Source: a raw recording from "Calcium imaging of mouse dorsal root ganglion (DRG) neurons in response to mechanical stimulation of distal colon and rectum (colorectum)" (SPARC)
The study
The authors keep mouse dorsal root ganglia (T12 to S1) connected to the colorectum ex vivo, stimulate the colorectum mechanically (distension, mucosal shear) and then chemically, and image ganglion neurons to learn which respond and where they lie.

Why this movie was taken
It is one of many recordings made to survey responses across ganglia, not chosen for its content, and may be uneventful. It shows the L5 ganglion of a female, 16.7 weeks, saline group. VGLUT2 sensory neurons express GCaMP6f (brighter when calcium rises); widefield. The file name indicates mucosal shear, fluid flow along the colorectal lining (20-30 ml/min in the record); onset times are not recorded. Only a small share of a ganglion's neurons serve the colon. Top: fluorescence as deposited, reduced in size. Bottom: same field, aligned, each spot's rise over baseline relative to its surroundings (black none, white 4%), lightly smoothed; it hides field-wide changes, and movement, focus shifts or debris can light it up; rings or crescents are probably dust. 175 frames, 0 to 34.8 s, about 0.2 s apart, one kept in 12, so brief events can be missed. Scale unknown; the record's pixel size and frame rate do not fit this file.

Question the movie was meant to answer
Do any neurons in this ganglion change calcium during the recording, and if so which, when and for how long?

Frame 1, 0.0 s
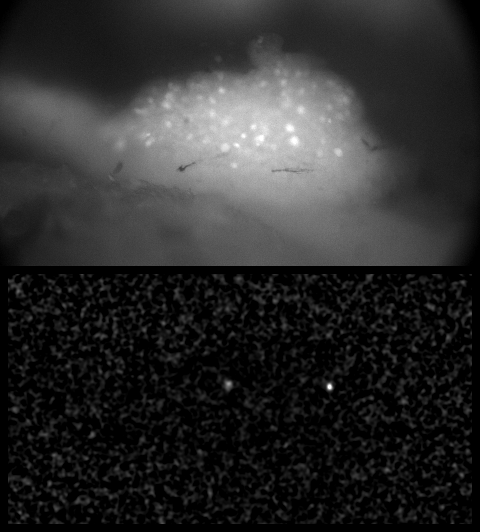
The L5 dorsal root ganglion holds the cell bodies of sensory neurons, seen here as many round somata crowded in the domed ganglion, with a nerve or root probably leaving at one side. Each soma sits on a branched axon, one arm running to peripheral tissue and the other toward the spinal cord. Force on a colorectal ending opens mechanically gated channels; if spikes follow and invade the soma, voltage-gated calcium channels open and GCaMP6f brightens. Calcium clears more slowly than the spike, so the signal outlasts firing. Mucosal shear should test endings sensitive to flow along the lining, but few are expected here: in a similar preparation only 7 of 791 colorectal afferents lay in L5, and all seven answered strong distension rather than shear (PMC6513768).

Resting brightness mainly reflects GCaMP amount, resting calcium and depth, so the brightest somata are not necessarily active. Two spots already exceed their baselines: a compact, strong one over a small soma toward one flank of the ganglion, and a broader, weaker one nearer its middle, beside a bright soma rather than on it, so that cell is probably dim or deeper. Their calcium is probably raised already, through ongoing firing or a response begun before recording. Without the stimulus time, shear cannot be credited, and a falling signal would fit recovery or cell-specific bleaching. The other neurons show no rise above noise.

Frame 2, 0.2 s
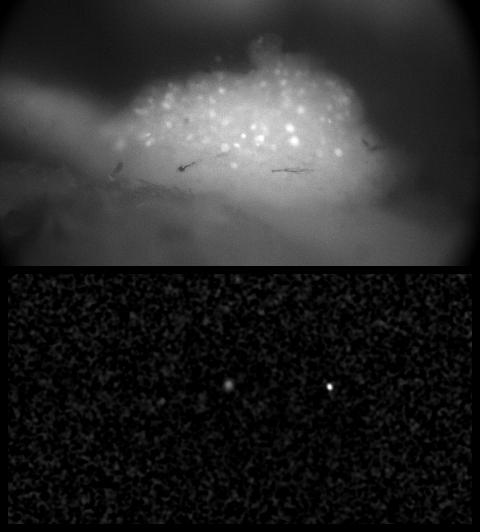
The same two neurons keep their calcium above baseline, and no other cell clearly joins them. Both signals stay in place over 0.2 s while the surrounding flicker reshuffles and weakens, so they are unlikely to be chance noise. The neuron nearer the middle now gives a rounder, more even signal of about the same strength; this fits a whole soma seen with less noise better than fresh calcium entry.

The flank neuron shows no visible decline, but its signal is near the display's ceiling, so a small fall or rise could be hidden. Calcium is cleared from a soma by pumps, exchangers and buffering, and in sensory somata this commonly takes longer than 0.2 s. Continued firing and slow recovery from an earlier burst therefore both remain possible. The flank signal is also unusually compact, so a small neuron is likely but debris is not excluded.

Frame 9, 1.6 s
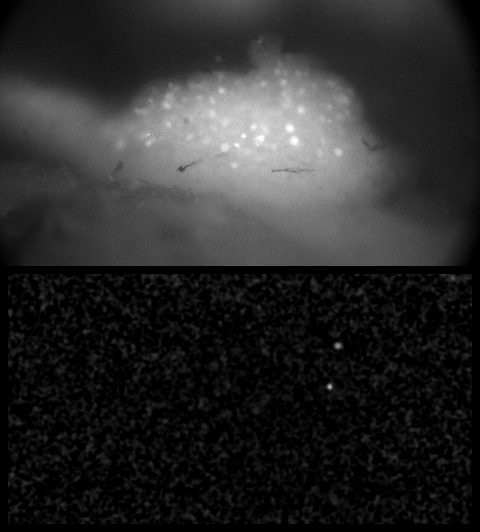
A third neuron starts a calcium rise while the two earlier ones recover. The new responder lies on the same flank as the compact soma but nearer the dome's edge. Its fluorescence is at baseline at 1.2 s, about 5% higher at 1.4 s and still raised at 1.6 s. So fast a rise, in one soma-sized spot, fits one spike or a short burst invading the soma and opening voltage-gated calcium channels; in similar ganglia a single spike usually lifts GCaMP6f by more than 3% (PMC6513768).

The neuron nearer the middle fades steadily into the background by about 1.4 s, and the flank neuron dims more slowly without moving. This favours recovery from firing before or around the start of recording, with calcium being pumped out and buffered, over sustained firing. The flank cell's slower fall, with a time constant near 3 s against about 1 s in the middle cell, may reflect a larger load, slower clearance or a few continuing spikes.

Opposite changes in different cells argue against a shared focus shift. The staggered timing could reflect spontaneous firing or different responses to shear; without the onset time, neither can be chosen.

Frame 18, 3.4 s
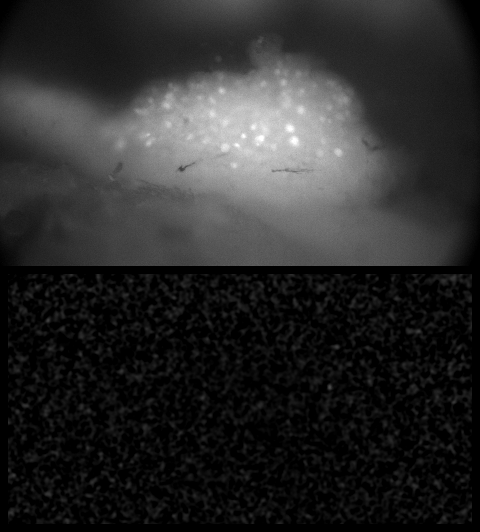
The flank neuron is completing its recovery, while the third responder's rise has already ended. The flank signal fades smoothly in place from 1.6 s to a faint trace at 3.4 s, with no renewed rise. This slow, one-way fall fits pumps, exchangers and buffering lowering somatic calcium after a burst that began before recording. It makes sustained firing less likely and a real soma more likely than drifting debris.

The third signal, still strong at 1.6 s, is near noise by 2.0 s and has not returned by 3.4 s. One spike or a very short burst could do this if the calcium load was small and quickly cleared: sensory somata in a similar preparation usually return to baseline within 1 to 2 s (PMC6513768), so this cell is at the fast end rather than outside the range. The ganglion stays in register and the spot is round, so tissue movement at the dome's edge is an unlikely cause.

No other neuron rises above noise, so nothing here suggests a sustained response to shear.

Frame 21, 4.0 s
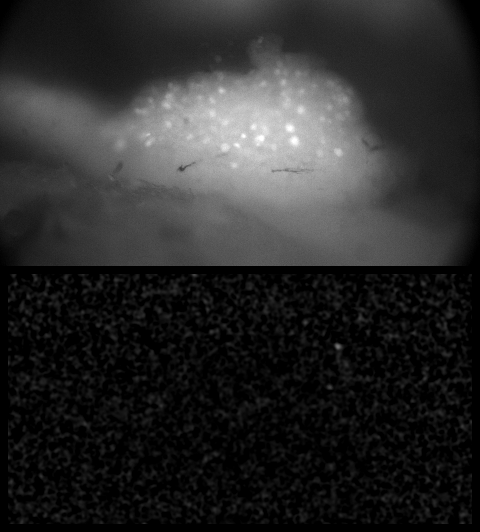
The neuron near the dome's edge, on the same flank as the recovering soma, fires again about 2 s after its first rise. Its fluorescence is at baseline at 3.4 s, about 6% higher at 3.6 s and already falling by 4.0 s, without moving, and the spot coincides with the third responder's. The step up within 0.2 s and the prompt fall match its first event, as expected if each is one spike or a tight burst reaching the soma and admitting a small, quickly cleared calcium load.

Recurrence at one fixed spot makes a passing particle unlikely, and the surrounding tissue does not shift. Repeated brief firing could be spontaneous or driven by shear, and the frames cannot separate these.

The earlier flank neuron keeps only a faint trace, consistent with a slow final phase of calcium clearance. A weak smear beside the active cell is too close to noise to count as another responder.

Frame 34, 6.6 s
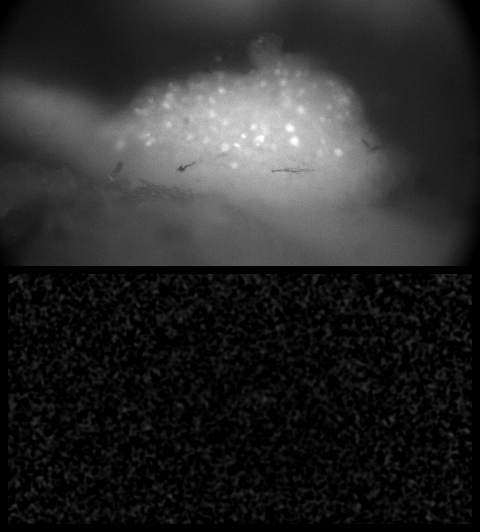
The neuron near the dome's edge fires once more before its calcium returns to baseline. Its fluorescence, falling at 4.0 s, steps up again at 4.4 s to about 8%, is about half that by 4.8 s and is near noise from 5.2 s, always at the same spot. Extra spikes reopened voltage-gated calcium channels before clearance had finished, so the second step probably adds to what remained of the first. The fall, with a time constant near 0.5 s, fits a small load; recovery within about a second is at the fast end of the 1 to 2 s usual for these somata (PMC6513768).

The earlier flank neuron loses its last trace by about 4.4 s, completing its recovery. No other soma-sized rise persists through 6.6 s. Activity so far is thus sparse and brief; if shear was flowing throughout, it drove no visible sustained response, but its timing is unknown.

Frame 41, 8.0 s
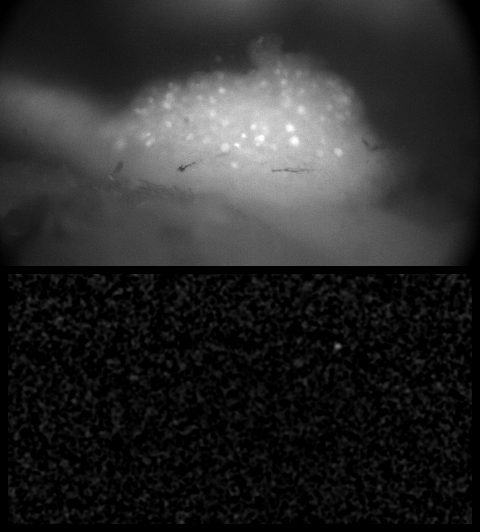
The neuron near the dome's upper edge, on the flank away from the nerve trunk, begins a new calcium rise after more than two seconds of quiet in this cell. Nothing soma-sized stands out from noise through 7.8 s, then its fluorescence is about 6% higher at 8.0 s. A rise within 0.2 s, confined to one small spot, fits one or a few spikes invading a soma and opening its voltage-gated calcium channels.

The spot coincides with the neuron that fired near 1.4 s and from 3.6 to 4.8 s, so this is its third bout, roughly 3 s after its calcium returned to baseline. The step is about the size of the earlier ones, as if each bout began with a similar small number of spikes. Such intermittent firing could be spontaneous or follow fluctuations in shear. The signal appears only in the latest frame, so its duration is unknown. The earlier flank and middle neurons show no renewed rise, so no group response is visible.

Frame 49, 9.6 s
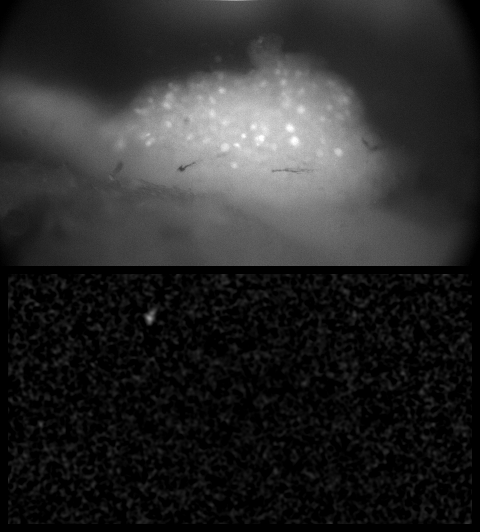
The neuron near the dome's edge, away from the trunk, ends its brief calcium rise: it stays raised at the same spot at 8.2 s, is much weaker by 8.6 s and reaches baseline by about 9.6 s. One or a few spikes with a small, quickly buffered load would do this, and the course fits the 1 to 2 s recovery usual for these somata (PMC6513768).

A neuron in the upper middle of the ganglion probably makes a small rise of its own. A compact, stationary spot appears at 8.4 s, is clearest near 8.6 to 8.8 s at about 1.5 to 2%, and is lost by about 9.4 s. That is small for even one spike, as expected from a deep or dim soma blurred by the tissue above it. A broader patch at the trunk-side shoulder has no matching rise in the fluorescence itself, so it is not counted as a responder.

The strongest new signal is probably not a neuron. It glides steadily toward the ganglion from 8.6 to 9.6 s, still in the bath beyond the dome's edge, whereas a soma would brighten in place. Drifting debris fits best, and no group response to shear appears.

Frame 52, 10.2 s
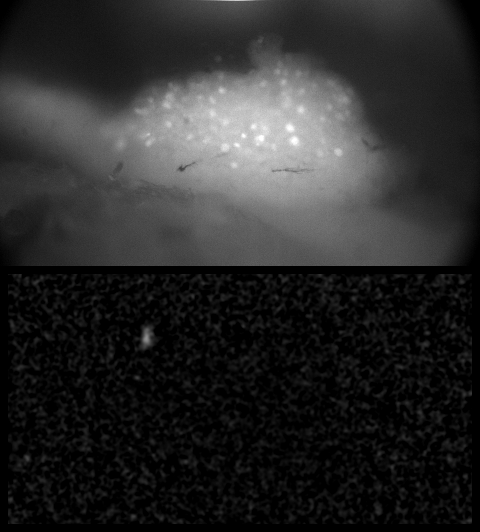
The ganglion is silent: no soma shows a calcium rise above noise between 9.6 and 10.2 s. The faint patch at the trunk-side shoulder is no stronger than the flicker around it and the fluorescence beneath it does not change, so nothing there suggests a slowly clearing calcium load.

The strong signal keeps gliding toward the shoulder, still in the bath just beyond the tissue, and lengthens roughly along its path. A neuron's calcium signal would stay with its soma, so this strengthens the reading of drifting debris. If it crosses the ganglion next, fluorescence from somata beneath it could change without any firing. The neurons near the dome's edge and in the upper middle are back at baseline, and no response to shear can be identified.

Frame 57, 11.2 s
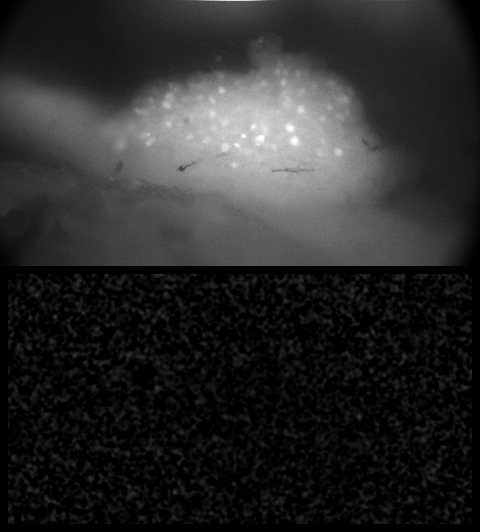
The ganglion's neurons remain quiet: no soma begins a clear calcium rise between 10.2 and 11.2 s.

The drifting signal reaches the ganglion's trunk-side shoulder, dims from 10.4 s and is gone by about 11.0 s, while a dark patch appears just ahead of it over the shoulder at 10.8 s and persists to 11.2 s. The patch lies on the same line of travel, and fluorescence beneath it falls by about 2 to 3%. Debris probably scatters light against the dim bath but blocks fluorescence from the brighter tissue, so the patch is more likely shading than somata lowering their calcium. Somata under it could look less active than they are, so this part of the ganglion cannot be judged for the moment. Shear still has no identifiable response.

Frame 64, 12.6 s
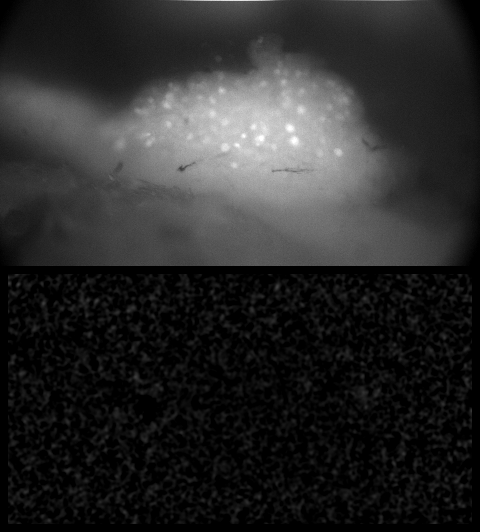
The ganglion's neurons stay near baseline, and none begins a clear calcium rise. The dark patch over the trunk-side shoulder moves steadily from near the dome's edge toward the ganglion's base between 11.2 and 12.6 s, passing over different somata in turn. A fall in one neuron's calcium would stay with its soma, so this strengthens the reading that drifting debris is blocking their fluorescence. Faint brightening beside it at 12.4 to 12.6 s is probably produced by comparing tissue with its shaded surroundings, not by firing.

On the flank away from the trunk, a weak, broad patch appears near the dome's edge at 12.6 s. It could be the start of a small calcium rise, but it is barely above noise and present only in the latest frame, so it is not yet a responder. Somata under the debris cannot be judged reliably. Elsewhere, shear, if it is flowing, evokes no visible response.

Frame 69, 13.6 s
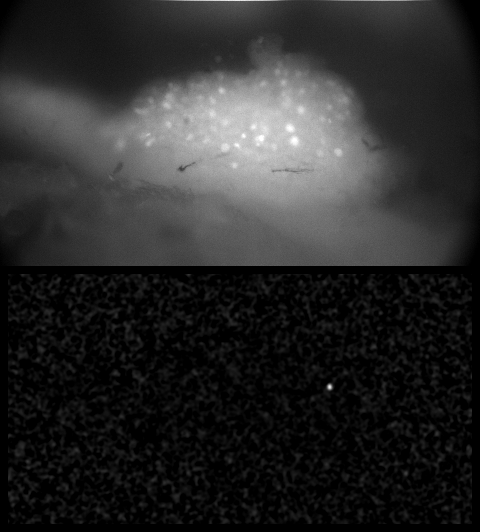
The small neuron on the flank away from the trunk begins the strongest calcium rise whose onset this recording has caught. Its fluorescence leaves baseline near 12.8 to 13.0 s and climbs without a break; in the rise over baseline it is faint at 13.2 s, clear at 13.4 s and nearing the display's ceiling at 13.6 s, fixed over a small soma that now also stands out in the fluorescence image. A climb that goes on for most of a second is too slow for a single spike and suggests repeated spikes, each admitting calcium before the last load is cleared. The signal sits exactly where the flank neuron was recovering at the start, so the same cell is active a second time.

The weak patch nearer the dome's edge lingers at 12.8 s, then sinks toward noise without becoming a convincing response. The debris shadow fades at the ganglion's base by 13.6 s, and the trunk-side somata it crossed show no rise. One neuron active alone could be a shear-sensitive afferent or spontaneously active.

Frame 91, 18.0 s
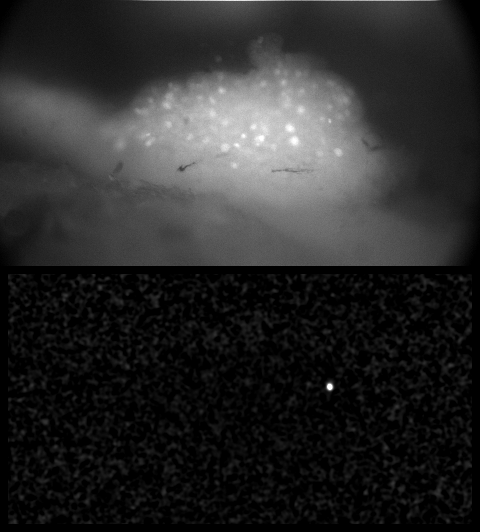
The small flank neuron carries its calcium rise into the longest response whose beginning the recording has caught. The rise over baseline nears the display's ceiling by 14.0 s and stays there through 18.0 s, but the soma's own fluorescence is not clipped and shows more: it climbs until about 15.6 to 16 s, some 14% above its level before onset, then sags slightly by 18.0 s. After its first response this same cell recovered with a time constant near 3 s. Continued spiking, with calcium entry outpacing and then roughly matching pumps and buffering, is therefore the likelier explanation. The roughly 3 s climb itself implies spikes adding up, because a single early burst would peak at once and then fall; the slight sag would fit firing that slows or adapts.

A slowly adapting afferent would keep firing like this during steady shear, but so could a spontaneously active neuron. No other soma shows a lasting rise, and the neuron near the dome's edge stays quiet. A single fixed, lasting source argues against debris or a general focus shift.

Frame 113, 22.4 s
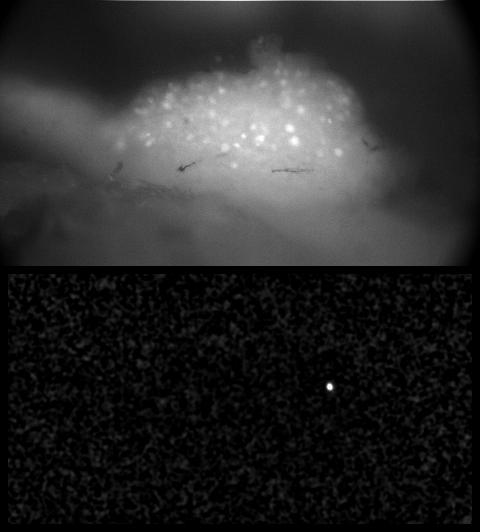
The small flank neuron keeps its calcium high for another 4.4 s, so its response has now lasted about 9 s. Its signal stays at the display's ceiling, but the soma's fluorescence shows that calcium is not constant: the earlier sag ends near 19 s at about 11% above the level before onset, and a slight second rise follows around 21 to 22 s. The cell lost most of its opening signal within about 3 s, so passive clearance of one early burst cannot hold calcium this steady. Repeated spikes are probably still reopening voltage-gated calcium channels, at a rate that drifts a little. Individual spikes would not be visible in a soma that clears calcium this slowly.

No other soma rises clearly above noise, and neither the dome-edge neuron nor the trunk-side shoulder shows renewed activity. If shear is flowing, it sustains at most one visible neuron here, as expected where few cells serve the colon; spontaneous firing fits equally well.

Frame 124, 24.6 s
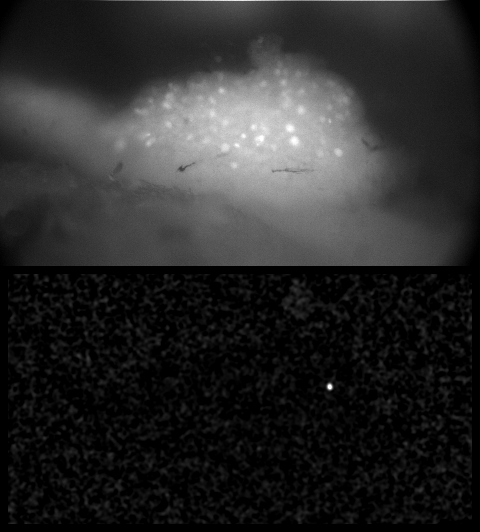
The small flank neuron still holds its calcium high, now more than 11 s after the rise began, but it has started to decline. Its signal stays fixed over the same soma near the display's ceiling, with a slightly smaller bright core by 24.6 s, and the soma's fluorescence falls by about a quarter between 22.4 and 24.6 s. Spikes have probably become less frequent, so calcium entry no longer keeps up with pumps and buffering. The fall is still slower than this cell's recovery at the start, which suggests some firing continues.

No other neuron joins it. A broad, faint patch appears beyond the dome's apex from about 23.8 s and shifts toward the ganglion by 24.6 s. It lies in the bath and moves, so it is probably out-of-focus debris rather than a calcium response. The dome-edge neuron stays quiet, and the frames still cannot tell whether shear or spontaneous firing drives the flank cell.

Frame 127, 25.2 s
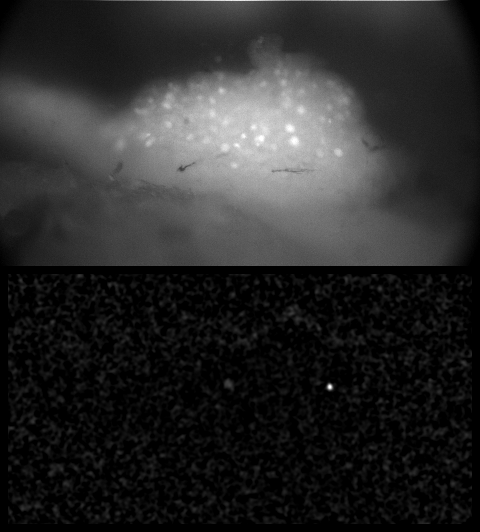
The neuron near the middle of the ganglion begins a new calcium rise while the small flank neuron is still raised. Its soma-sized patch is absent through 25.0 s and about 2% above baseline at 25.2 s. An onset within 0.2 s fits one or a few spikes invading the soma and opening voltage-gated calcium channels. The patch is broader and weaker than the flank signal, as expected from a larger or deeper, blurred soma. It sits exactly where the middle neuron was recovering at the start, so that cell is probably firing again; how long the rise lasts is not yet known.

The flank neuron keeps a strong signal at the same soma, but its fluorescence goes on falling, which fits less frequent firing and continued clearance. The faint patch beyond the apex drifts to the dome's edge and weakens, supporting out-of-focus debris. Two cells with onsets 12 s apart do not suggest a shared response to shear starting.

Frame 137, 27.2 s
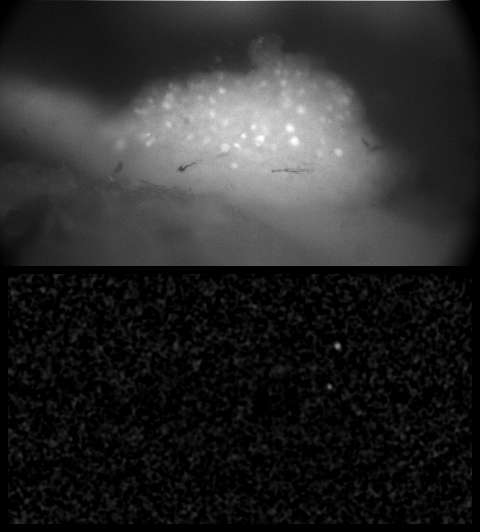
The small flank neuron is now clearly recovering, about 12 to 14 s into its response: its signal falls steadily in place from near the display's ceiling at 25.2 s to a weak spot at 27.2 s. The fall has about the same time constant, near 3 s, as its recovery at the start, so this is probably the cell's own clearance rate. Repeated spikes therefore sustained calcium entry until shortly before this decline, then slowed or stopped.

As it fades, the neuron near the dome's edge on the same flank fires again. Its fluorescence steps up at 26.2 s, falls back and steps up higher at 26.8 s, so separate spikes or small groups, each quickly cleared, explain it better than one long climb. A small rise of about 1.3% at 26.8 to 27.2 s marks the upper-middle neuron that probably fired near 8.6 s. Opposite changes in neighbouring cells argue against a focus shift, and none reveals when shear began.

The middle neuron's rise weakens through 25.6 s and is gone by 25.8 s, a brief event of about 0.6 s that fits one or a few spikes. A dark patch moving from apex toward base fits the debris shading somata.

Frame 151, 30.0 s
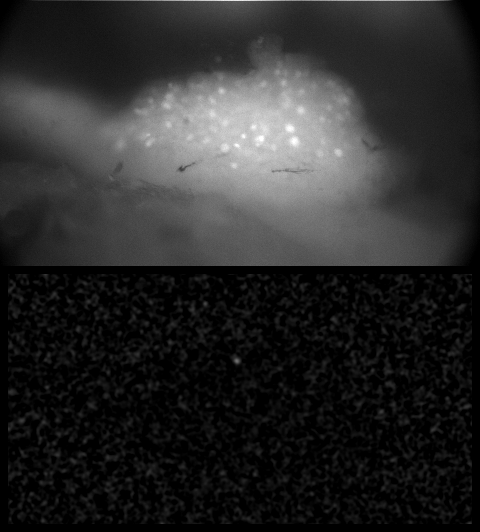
The neuron near the dome's edge fires in at least two bouts, while the flank neuron finishes recovering and a cell in the upper middle of the ganglion begins a calcium rise. The dome-edge signal peaks at 27.6 s, returns almost to baseline by 28.4 to 28.6 s, steps up again by about 7% at 28.8 s and is gone by about 29.6 s. Separate spikes or spike groups, each admitting a small load cleared with a time constant near 0.4 s, explain this. The tissue does not shift, and the rises keep the same place, size and speed as the cell's earlier ones, so movement is an unlikely cause.

The flank neuron loses its last trace between 28.2 and 28.8 s, ending a response of about 15 s.

The new signal is absent at 28.6 s, clear from 29.0 s and strongest near 29.6 s, fixed in place where the smaller rises near 8.6 and 27 s appeared, so this cell now has a convincing response. No conspicuously bright soma marks the spot, so it may be deep or weakly labelled. These staggered patterns suggest independent firing, but do not exclude different sensitivities to shear.

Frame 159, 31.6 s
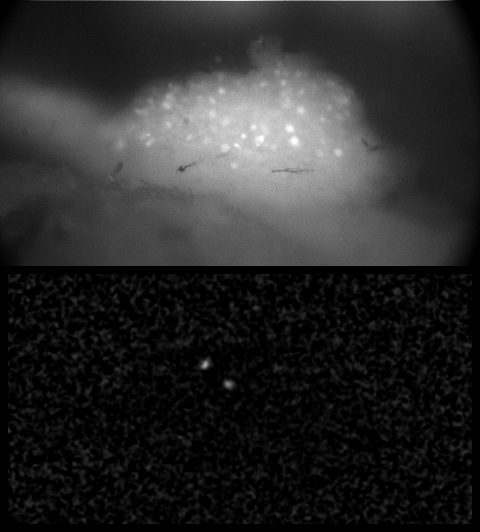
Two neurons raise their calcium almost together as the upper-middle cell recovers: one on the trunk side, and the middle neuron that was already raised at the start and fired briefly near 25.2 s. Neither is above noise at 30.2 s, and both are clear by 30.6 s. The trunk-side cell climbs steadily and is still rising at 31.6 s, as if several spikes were adding calcium faster than it is cleared. The middle cell instead rises in two steps, at 30.6 and 31.2 s, with a dip between, and is starting to fall by 31.6 s; each step is about the size of its brief event at 25.2 s, which fits separate spikes or small groups.

The upper-middle neuron dims to a trace by 30.6 to 31.0 s and is then lost, a brief response of about 2 s. The signals stay fixed and well separated, and the tissue around them does not shift, so debris and movement are unlikely.

This is the nearest to a synchronous onset seen here. A shared stimulus, possibly a change in shear, could recruit both, but the middle neuron has fired twice without the trunk-side cell, so coincidence is at least as likely. The flank and dome-edge neurons stay quiet.

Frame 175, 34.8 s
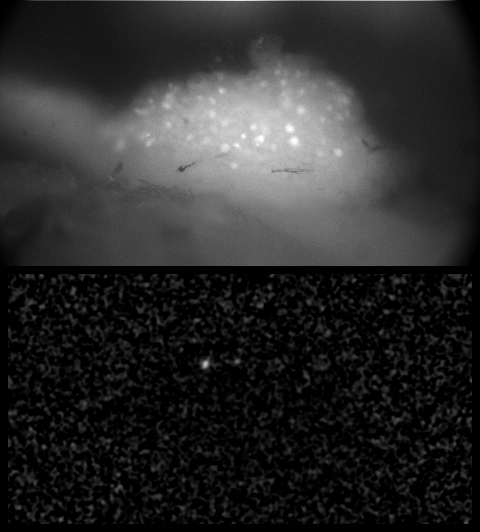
The two neurons that rose together now part ways: the trunk-side cell keeps its calcium raised to the end of the recording, over 4 s since onset, while the middle one falls close to baseline by 32.0 to 32.2 s. The trunk-side fluorescence reaches about 4% by 32.0 s and holds there without a lasting decline, so repeated spikes probably sustain it; clearance alone would show a steady fall. The middle cell's drop, with a time constant near 0.5 s, fits quick removal of a small load after a few spikes. A shared trigger could still have reached endings that adapt differently, but the pairing alone is weak evidence for shear.

The upper-middle neuron that recovered near 31 s starts another rise at the same spot: small at 32.4 to 33.2 s, strong and compact at 33.8 s at almost 5%, and falling but still visible at 34.8 s. A few early spikes followed by a denser burst would give this shape, and its end is not recorded.

The recording thus shows five credible active neurons with staggered activity, from events of under a second to roughly 15 s in the flank neuron. Without shear timing, none can be called colonic.

